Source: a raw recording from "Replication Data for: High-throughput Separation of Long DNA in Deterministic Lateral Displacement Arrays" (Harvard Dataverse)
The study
Purified, dye-stained DNA is driven by pressure through a PDMS micropillar array (pitch about 18 µm, gaps 2.8 µm, row shift 1/50). In DLD, objects above a critical size are bumped sideways by the pillars while smaller ones follow the flow. There are no cells or enzymes; transport is passive. The authors vary DNA length, concentration and flow speed.

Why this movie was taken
It is one of a series on long DNA mixed with short DNA, at three lambda concentrations and several pressures. Here lambda DNA (48.5 kbp, 117 µg/mL) is mixed with a 0.25-10 kbp ladder (100 µg/mL) in 1x TE plus Pluronic, at 200 mbar, about 1.4 mm/s in the gaps. The outlet region is shown; sample entered along one side beside DNA-free buffer. Left panel: lambda (YOYO-1); right: ladder (YOYO-3), same region and time (sides, dyes and right-to-left flow inferred; bleed-through uncorrected). Pillars are unstained. Widefield, 10x, 1.6 µm/pixel; 220 raw frames 51.7 ms apart (50 ms exposure), 24.27-35.60 s of a 60 s recording; flow start unknown. Moving DNA is motion-blurred and apparent motion may be aliased. Contrast is fixed separately per panel.

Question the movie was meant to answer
How are the long and short DNA distributed across the array outlet at this concentration and pressure, and is that distribution steady?

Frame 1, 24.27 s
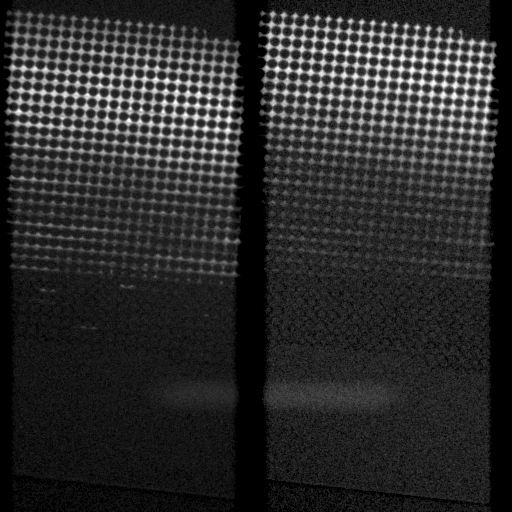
This is a passive sorting device in which pressure-driven flow carries stained DNA through a tilted pillar array, with no cells or enzymes acting. Coils larger than the critical size, probably about 0.6 µm for these gaps and row shift, should be bumped sideways at each pillar, while shorter fragments weave along with the flow. Relaxed lambda coils are known to exceed a micrometre, but they are soft: shear can stretch them, and 117 µg/mL is close to the overlap concentration (400 µg/mL is about four times it; PMC10893274), so size alone may not set their path. The experiment asks where each population exits and whether that pattern holds.

Flow is already established, and separation is partial. The ladder is concentrated from the side wall inward and fades gradually, as expected for DNA that stayed near the sample's probable entry side. Lambda is also abundant there, but its brightest band lies several rows in from the wall, and a weaker population extends farther across, ending abruptly about three quarters of the way across the roughly 30 pillar rows. These displaced molecules form thin tracks along the pillar rows, consistent with bumping, and a few isolated streaks lie beyond the edge. The ladder's faint matching tail could be longer fragments or lambda bleed-through. One frame cannot show whether this distribution is steady.

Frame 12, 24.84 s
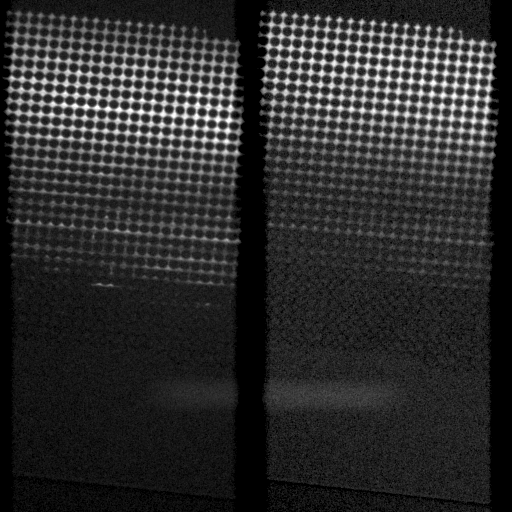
The sorted pattern holds overall, but the displaced lambda arrives in pulses, so its outer part is not steady on this timescale. Both main populations keep their positions, with lambda densest several rows in and the ladder densest near its side wall. Beyond them, a bright lambda segment enters from upstream and runs along one pillar row to cross the view in roughly 0.4 s, about 0.9 mm/s, while several other tracks fade. The outer edge has become patchier, so its earlier sharpness was partly momentary.

One isolated lambda object beyond the edge advances downstream at roughly 0.6 mm/s and keeps to its row, as expected for bumping. This supports the inferred flow direction, and its streak is probably mostly motion blur rather than stretched DNA. The pulses probably reflect uneven lambda concentration upstream, perhaps entanglement or transient clumping. Their copies in the ladder channel are about three times stronger, relative to lambda, than the copy of the isolated object. Bleed-through should be a fixed fraction, so it cannot account for all of the pulses' ladder signal; some ladder DNA, or its dye, probably travels with the lambda.

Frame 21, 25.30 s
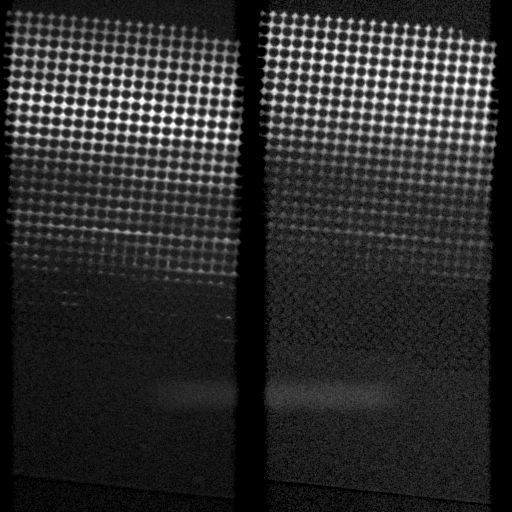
The dense lambda population now fluctuates too, so the earlier note that it keeps its position applies only to the rows nearest the wall. On its channel-centre side, rows thin out downstream while a fresh lambda-rich pulse enters upstream, widening the band by one to two rows and advancing at very roughly 0.8 mm/s. The ladder channel brightens in the same place, more strongly than bleed-through alone should allow, so both DNAs probably arrive in one concentrated parcel. The rows nearest the wall barely change in either channel. Steady brightness there cannot itself exclude a change in flow, because a uniformly filled row looks the same at any speed; but the changes sit in particular rows and travel downstream, which fits uneven concentration upstream.

Beyond the edge, the earlier isolated lambda object leaves downstream. Two others keep to separate rows, but the outer one, at about 0.7 mm/s, nearly catches its neighbour, at about 0.5 mm/s. They probably ride at different depths or distances from the pillars. New, fainter lambda streaks enter still farther across, so a few strongly displaced molecules or clumps continue to arrive.

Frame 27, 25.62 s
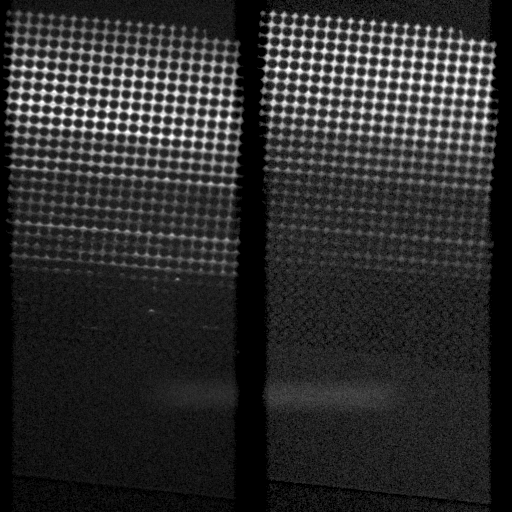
The lambda-rich parcel that entered upstream has now swept through the view, so the dense population is wider along most of its visible length. Its front moves downstream at roughly 0.9 mm/s and leaves the band ending sharply at one bright pillar row, beyond which lambda is dim. That step suggests that rows act as lanes with little exchange between them. Farther out, another lambda group also fills in downstream, while one bright row persists throughout. The ladder shows the same faint step, while the rows nearest the wall stay unchanged in both channels. A change confined to a few rows again points to uneven supply, with the two DNAs probably carried together.

Isolated lambda objects travel at different speeds within their rows: the outer one keeps near 0.7 mm/s and overtakes a compact spot moving at about 0.4 mm/s. Another spot, just at the edge, makes only about 0.2-0.3 mm/s. The slowest are probably compact clumps near pillars or the floor or ceiling, where flow is slower, or are briefly snagging.

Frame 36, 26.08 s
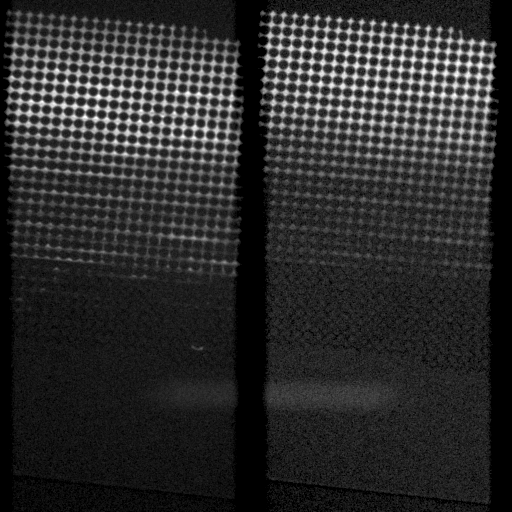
The lambda-rich parcel is leaving, so the widened dense population relaxes to a more gradual edge. The bright pillar row that bounded it fades upstream first while staying brighter downstream, as expected when the parcel's trailing end travels along its lane. The ladder's faint step disappears too, while the rows nearest the wall stay dense in both channels, so the change again belongs to particular lanes.

Farther out, the bright lambda row I said persisted empties, and a fresh segment then enters upstream nearby, advancing at roughly 1 mm/s. It was therefore a long pulse, not a permanent track.

A new lambda object travels in the next-to-last pillar row, almost at the array's far edge, at only about 0.1 mm/s on average, pausing and then moving on. Something can therefore be displaced across nearly the whole array. It ends as an arc about one pillar pitch long, probably its blurred path around a pillar, though a draped, stretched molecule is possible. This stop-and-go supports transient snagging of a clump. The slow spot at the edge also sped up, to about 0.4 mm/s, so its slowness was temporary.

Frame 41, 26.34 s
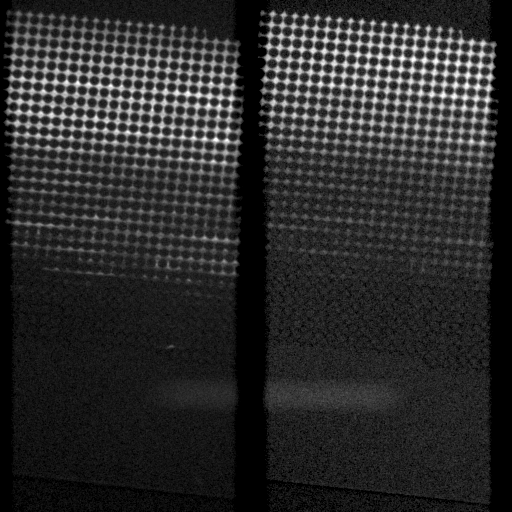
The lambda supply stays uneven: as the last remnants of the previous parcel drain downstream, a brief new rise enters upstream and adds about a row to the channel-centre side of the dense band, again ending sharply at a pillar row. The ladder brightens there too, while the rows nearest the wall hold in both channels.

Farther out, the lambda pulse that had just entered crosses to the downstream end at about 1 mm/s. A second streak follows at similar speed just beyond the former edge, so pulses also shift the outer limit of displacement. Some short lambda streaks span the gaps between neighbouring rows. They stay in the same gaps for about 0.2 s while the pulse runs past below them, so they are probably DNA caught or draped between pillars rather than lambda crossing freely from lane to lane.

The far-out lambda object still averages only 0.15-0.2 mm/s. It contracts to a compact spot while briefly paused, then becomes a hook and short streak on moving again, close to where the array's far edge steps in by one row. Snagging at that irregular edge, or blurred motion around pillars, could explain this; recoil of a stretched molecule remains possible.

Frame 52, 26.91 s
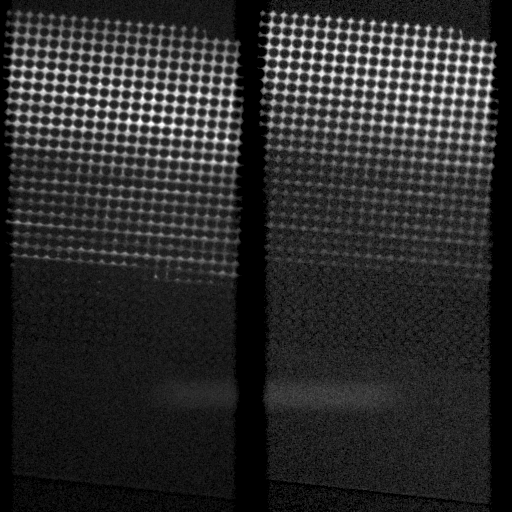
The lambda supply remains pulsed in the dense band as well as at the outer edge. After the brief rise drains, the band's upstream margin falls back by about a row and then, from about 26.6 s, widens by roughly one and a half rows as another lambda-rich parcel enters, with a graded rather than stepped edge; the downstream margin stays narrow because the parcel has not reached it. The rows nearest the wall hold in both channels.

Farther out, two long lambda pulses enter upstream and travel side by side at roughly 0.9 mm/s in separate rows, then largely leave downstream. Their similar timing suggests that one concentration surge was split among lanes, rather than chance single molecules. Ladder-channel copies accompany them, probably partly co-transported DNA. As they pass, the outermost streaks drain away and the population ends along one row, except upstream, where an extra row is occupied. Short streaks there stand in the gaps between rows, probably DNA held between pillars.

The far-out lambda object stops hesitating and runs along the array's last row at about 0.5 mm/s before leaving. This supports transient snagging followed by release, and shows that its slowness was not a fixed property.

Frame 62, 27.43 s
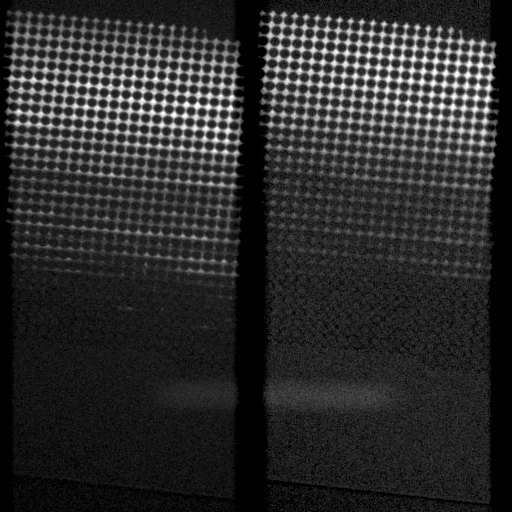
Another lambda-rich rise enters upstream and extends the dense population by roughly two rows, again ending sharply at one bright pillar row; it follows a graded rise that enters before it and passes downstream. The ladder gains a matching step, while the rows nearest the wall hold in both channels. The rises have come at uneven intervals of about half a second to a second, so no rhythm is evident. Besides uneven supply, elastic instability is possible: in other pillar arrays, concentrated long DNA forms travelling concentration waves (PMC10603618), but that was seen at several times the overlap concentration, so it is less expected here.

Farther out, a lambda pulse travels along one row at about 1 mm/s while an older outer pulse drains downstream. A fresh segment then fills neighbouring rows at the upstream edge, with faint ladder copies.

The outer limit loses its sharpness again. New lambda streaks appear several rows beyond it, and one keeps to its row at about 0.7 mm/s without visibly pausing, as expected for bumping without snagging.

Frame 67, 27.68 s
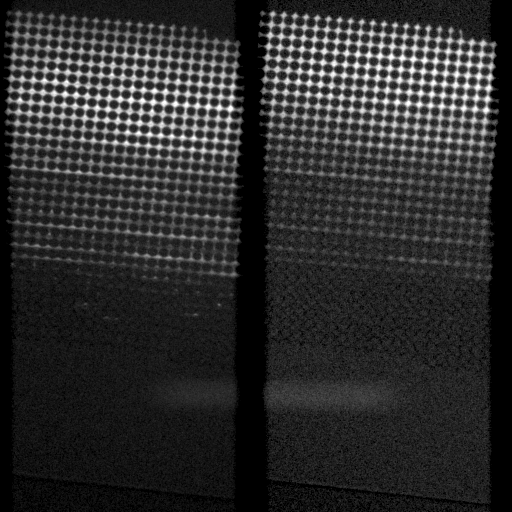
The latest lambda-rich rise is now passing out downstream, so the widened dense band narrows again from its upstream side. The pillar row that bounds it dims upstream while staying bright downstream, and the ladder's faint step shifts the same way. This is how a finite parcel carried along its lane should leave, so transport of uneven supply still explains the pattern, though it does not show how the unevenness arose.

At the outer edge, the lambda segment that entered upstream fills its row across the view at roughly 1 mm/s, while the older outermost streaks drain. The limit of displacement is again sharp along that row, apart from faint lambda beyond it upstream.

Farther out, one isolated lambda object keeps to its row at a steady 0.5-0.6 mm/s. Another contracts to a compact spot and averages only about 0.3 mm/s, with a brief pause, probably snagging or slower flow near a surface. Two more enter upstream at about 0.2-0.4 mm/s, so strongly displaced objects keep arriving.

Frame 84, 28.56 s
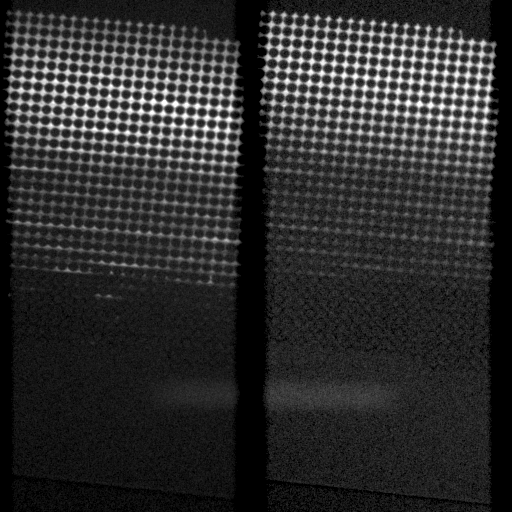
Lambda delivery surges again. After the last rise drains downstream, leaving the dense band narrower, a fresh lambda-rich parcel enters upstream near 28.1 s. It crosses most of the view within about half a second, roughly 0.65 mm/s, again adding about a row with a sharp pillar-row boundary. These inner lanes thus carry DNA more slowly than the lanes farther out, where pulses run at about 0.9 mm/s, perhaps because denser DNA is more viscous or because bumped molecules stay in faster streamlines. The rows nearest the wall change by only a percent or two in either channel. The rises so far are unevenly spaced, so they suggest irregular supply rather than a regular oscillation.

At the outer edge, displaced lambda moves out by about one row as new segments enter beyond the previous limit and run downstream, while older bright tracks drain. A short streak standing in a gap between rows probably marks DNA held between pillars.

The earlier isolated far-out lambda objects have left downstream. At least one replacement keeps to its row at roughly 0.6 mm/s, so strongly displaced molecules or clumps continue arriving, now sparsely.

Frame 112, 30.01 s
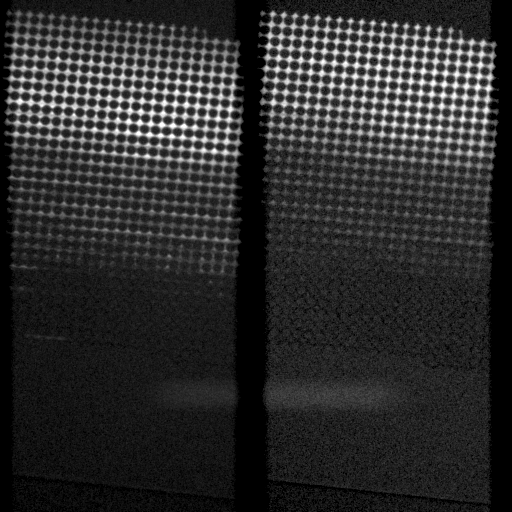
Lambda keeps arriving unevenly: two more rises enter upstream, near 28.6-29.0 s and 29.7-30.0 s. Each brightens the channel-centre side of the dense band, and the latest ends sharply at a pillar row upstream while the downstream part is still narrower. The ladder shows a matching step, and the rows nearest the wall hold in both channels. The spacing is irregular, so neither supply nor instability needs to have a rhythm.

The farther-displaced lambda weakens from about 29.2 s as bright tracks drain, and its limit retreats by about a row. A new upstream patch there fills gaps across several rows as well as along them; DNA in such gaps shifts from gap to gap far more slowly than the pulses in the lanes, so it is probably retained between pillars.

Sparse lambda objects still pass beyond the edge. One enters in the very last pillar row, crosses most of the view in about 0.26 s at roughly 1.2 mm/s, and passes one row inward where the array's far edge steps in. Strong displacement therefore need not mean slow transport, and the most displaced DNA has reached the far side of the array; the earlier slow objects probably snagged or rode near surfaces.

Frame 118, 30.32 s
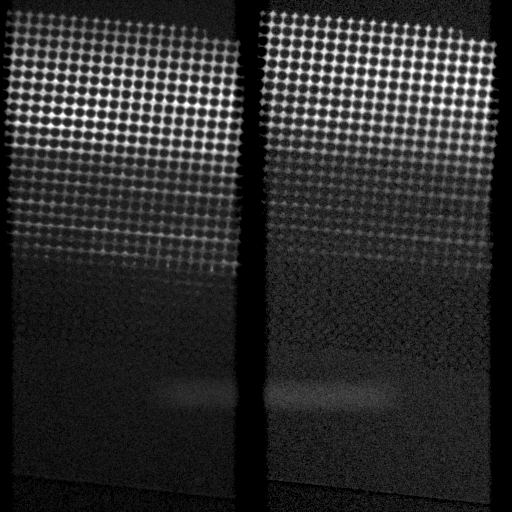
The latest lambda-rich parcel travels through and starts to leave, another local surge carried by the flow. Its brightest part shifts from the upstream to the downstream half in about 0.3 s. The pillar row bounding the dense band first fills downstream, then dims at its upstream end. The upstream core also becomes somewhat less dense, so this surge raised lambda within the band as well as at its margin. The ladder's step moves downstream too, and strongly enough that ladder DNA or its dye is probably carried in the same parcel.

Farther out, lambda from the upstream patch spreads downstream, brightening one row across most of the view. A fresh segment enters a previously dim row between this population and the dense band, so lanes fluctuate out of step, which a change in overall flow would not produce. The outermost downstream streaks drain, but short streaks still stand in gaps upstream, probably DNA held between pillars.

The fast far-out object leaves almost immediately, supporting its high speed. Only faint streaks remain just beyond the edge, showing how intermittent extreme displacement is.

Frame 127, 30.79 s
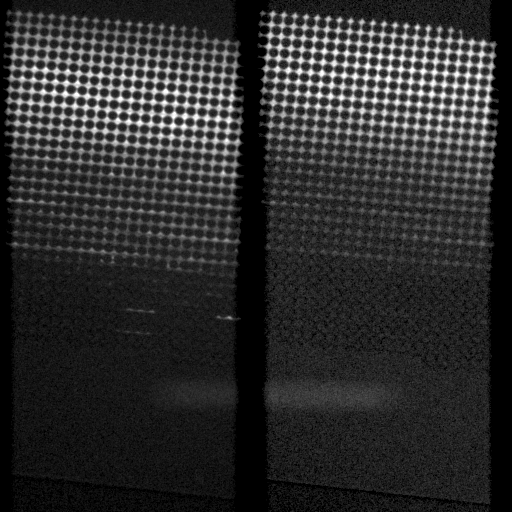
Lambda surges again, this time without a clear row-aligned step. As the previous parcel's margin drains, the dense band narrows downstream. From about 30.5 s its core brightens upstream and the rise spreads downstream, leaving a graded edge. The ladder's inner margin also recedes, while the rows nearest the wall hold in both channels, so uneven concentration in particular lanes still fits. This rise comes somewhat sooner than the last, so timing remains irregular.

Farther out, a short lambda segment enters upstream and crosses one row at about 1 mm/s without obvious spreading, as expected for a parcel confined to its lane. The outermost bright segment also runs downstream along its row, while another bright track drains.

Well beyond the edge, two lambda objects enter almost together in separate rows at about 1 mm/s, and a third follows in the first one's row. Their streaks, roughly 50 µm long, match the distance travelled in one exposure, so they are probably motion-blurred compact molecules or clumps. Their clustered arrival suggests that extreme displacement also comes in bursts.

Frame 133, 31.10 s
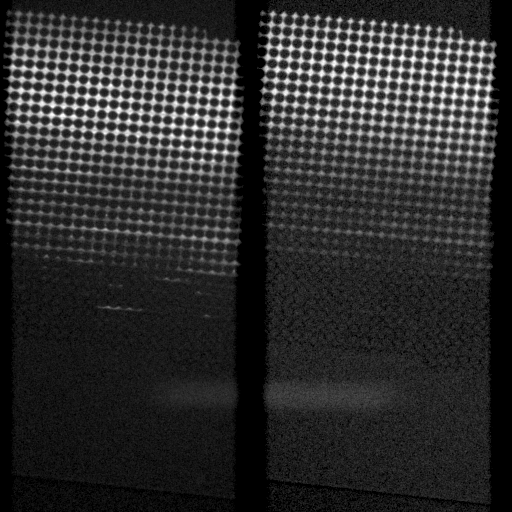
The graded lambda surge now widens the dense band, so it reaches the margin after appearing in the core. The rise extends one to two rows toward channel centre, most clearly upstream, without a sharp step. The ladder's inner margin shifts similarly, while the rows nearest the wall hold in both channels, again favouring uneven concentration in particular lanes.

Farther out, lanes remain out of step. One lambda segment enters upstream and advances along its row at roughly 0.7-0.9 mm/s, while the former outermost track drains downstream. New segments meanwhile fill a row beyond it upstream.

Well beyond the edge, the first two isolated lambda objects leave at about 1.1 mm/s, but the third makes only about 0.6 mm/s and lengthens from about 50 to 70 µm. That exceeds its blur of roughly 30 µm, so the compact-molecule explanation in my last note fails for this one. The remaining length also exceeds one lambda contour (about 16 µm unstained, somewhat more with dye), suggesting several molecules trailing in one lane or a clump being drawn out.

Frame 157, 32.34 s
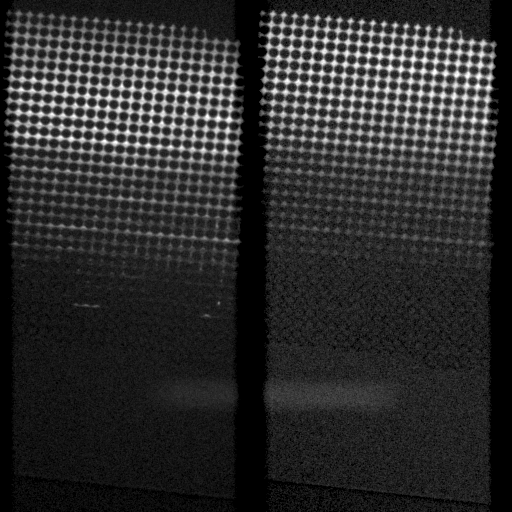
Lambda surges yet again, and this time the excess ends up bounded by a single lane. After the graded rise drains, narrowing the downstream margin, the dense core brightens from about 31.7 s. A bright row forms upstream at its channel-centre edge and by 32.34 s spans the view as a sharp step. Just beyond it, a separate lambda segment runs down another row at about 0.9 mm/s, so neighbouring lanes still carry different loads.

At the outer edge, a lambda pulse crosses and leaves, and the limit retreats by one or two rows. Just beyond it, lambda DNA snags: a faint U forms from about 31.5-31.8 s, draped along two pillar pitches (about 35 µm) with an arm rising into the gap at each end, and it stays in place to 32.34 s while other DNA runs past in neighbouring rows at 0.7-0.9 mm/s. Its total length, some 50-60 µm, exceeds one lambda contour, so it is probably several molecules joined or entangled. The other streaks standing in gaps are probably shorter versions of such capture.

Farther out, the long lambda streak leaves at about 0.7 mm/s, still at least 60 µm long, with a faint tail, supporting a clump or a train of molecules. Several others then appear close together near 31.9 s, another burst of extreme displacement.

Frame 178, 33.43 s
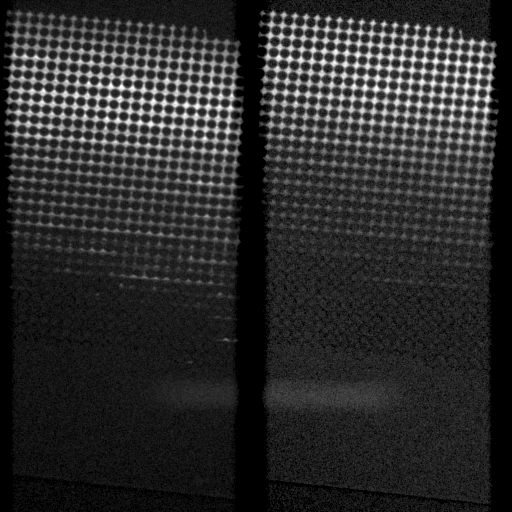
Lambda surges again, and the outer edge then expands, so the two parts of the population peak at different times. After the single-lane step drains from the downstream margin, a fresh lambda-rich parcel enters near 32.86 s and widens the dense band upstream by about a row. It moves downstream by 33.06 s and gives way to a graded edge by 33.43 s. The rows nearest the wall hold in both channels.

The U-shaped lambda stays draped around its pillars until at least 33.0 s, more than a second in all, before the refilling lane hides it. A captured strand can thus resist the flow that carries its neighbours past.

From about 33.3 s, displaced lambda occupies roughly two more rows upstream, ending a lull of about four seconds at the outer edge. One segment there runs along its row at about 0.8-1 mm/s, with a faint ladder copy.

Beyond this, the earlier isolated objects leave at about 0.5-0.6 mm/s in their rows, and one farther out travels at roughly 0.8-0.9 mm/s. Several new streaks then enter in separate rows together with the outer rise. That coincidence suggests a shared upstream disturbance, perhaps a concentrated or entangled parcel shedding clumps.

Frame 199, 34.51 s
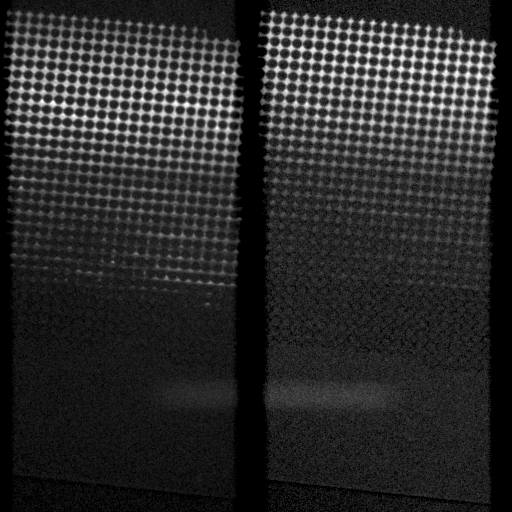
Another lambda surge passes through the dense band while the outer expansion is still travelling downstream, so the two remain out of step. A lambda-rich parcel enters near 33.8-34.0 s and widens the band upstream slightly, with a sharp pillar-row step. The step spreads downstream by 34.15 s; behind it the upstream margin then recedes by about a row and its rows dim, so the supply to the dense band is now falling below its usual level even as the outer edge is well fed. The ladder's inner margin briefly extends and then recedes in the same way, while the rows nearest the wall hold in both channels, again a change in particular lanes.

The outer rise crosses the view over roughly half a second, leaving displaced lambda about two rows wider downstream. A fresh segment upstream now renews its sharp limit. Streaks standing in the gaps recur there, probably DNA held between pillars.

Beyond the edge, two objects that arrived with the rise leave at about 0.7 and 0.9 mm/s, and a later one travels near 1 mm/s. Only a small spot remains, so that burst of extreme displacement was brief.

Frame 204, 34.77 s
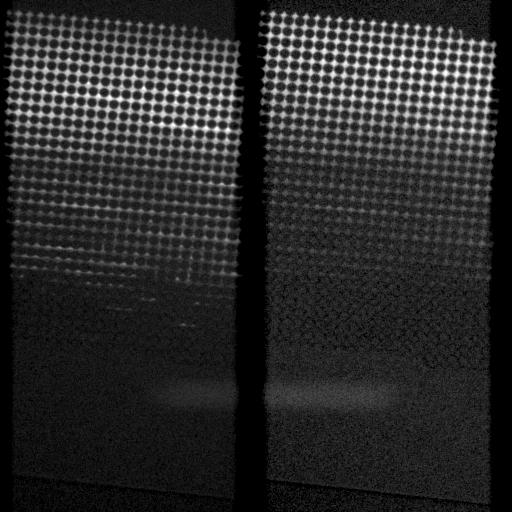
The dense band is now poorly supplied: its upstream margin retreats to its narrowest so far, more than a row inside its usual position, and the depleted stretch moves downstream. Against this low, one inner row brightens upstream from about 34.67 s and lengthens downstream at roughly 0.6-0.7 mm/s, with a matching step in the ladder, so recovery begins in a single lane. The rows nearest the wall hold in both channels.

Farther out, one lane carries a lambda segment across most of the view at about 1.1 mm/s. At the outer edge, the upstream segment moves downstream at about 0.8 mm/s and its tail drains the sharp limit it had renewed. Streaks spanning gaps across several rows follow upstream; like earlier ones, they probably mark DNA delayed between pillars.

Extreme displacement resumed almost at once, so the lull I inferred at 34.51 s was momentary. The remaining spot travels at about 0.4 mm/s and is overtaken by a new streak at about 0.85 mm/s, while a third, farther out, makes about 0.5 mm/s. Different depths or distances from pillars probably set these speeds.

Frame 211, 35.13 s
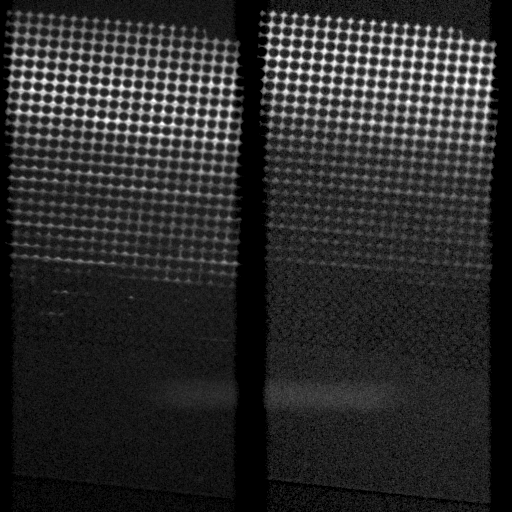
The single-lane rise travels through the dense band but only partly refills it. The bright row that entered upstream lengthens downstream and neighbouring core rows brighten across most of the view, yet the upstream margin gains little and stays about a row inside its usual position. Downstream, the margin becomes the narrowest so far as the earlier depleted stretch passes through. The ladder's inner margin is similarly drawn in, while the rows nearest the wall hold in both channels. Several weaker lambda rows beyond the band fill meanwhile, so lanes still change independently.

At the outer edge, a lambda segment enters near 34.82 s and runs along one row at about 1.1 mm/s, restoring a sharp limit as the older, outermost downstream streaks drain. Lambda then occupies rows beyond it upstream, where streaks still stand in the gaps between rows.

Farther out, an object at about 0.6 mm/s overtakes a slower one at 0.4 mm/s, while a third contracts to a compact spot, averaging 0.3 mm/s. Each keeps roughly to its row, so speed and displacement still seem separable. A faint new streak enters still farther across.

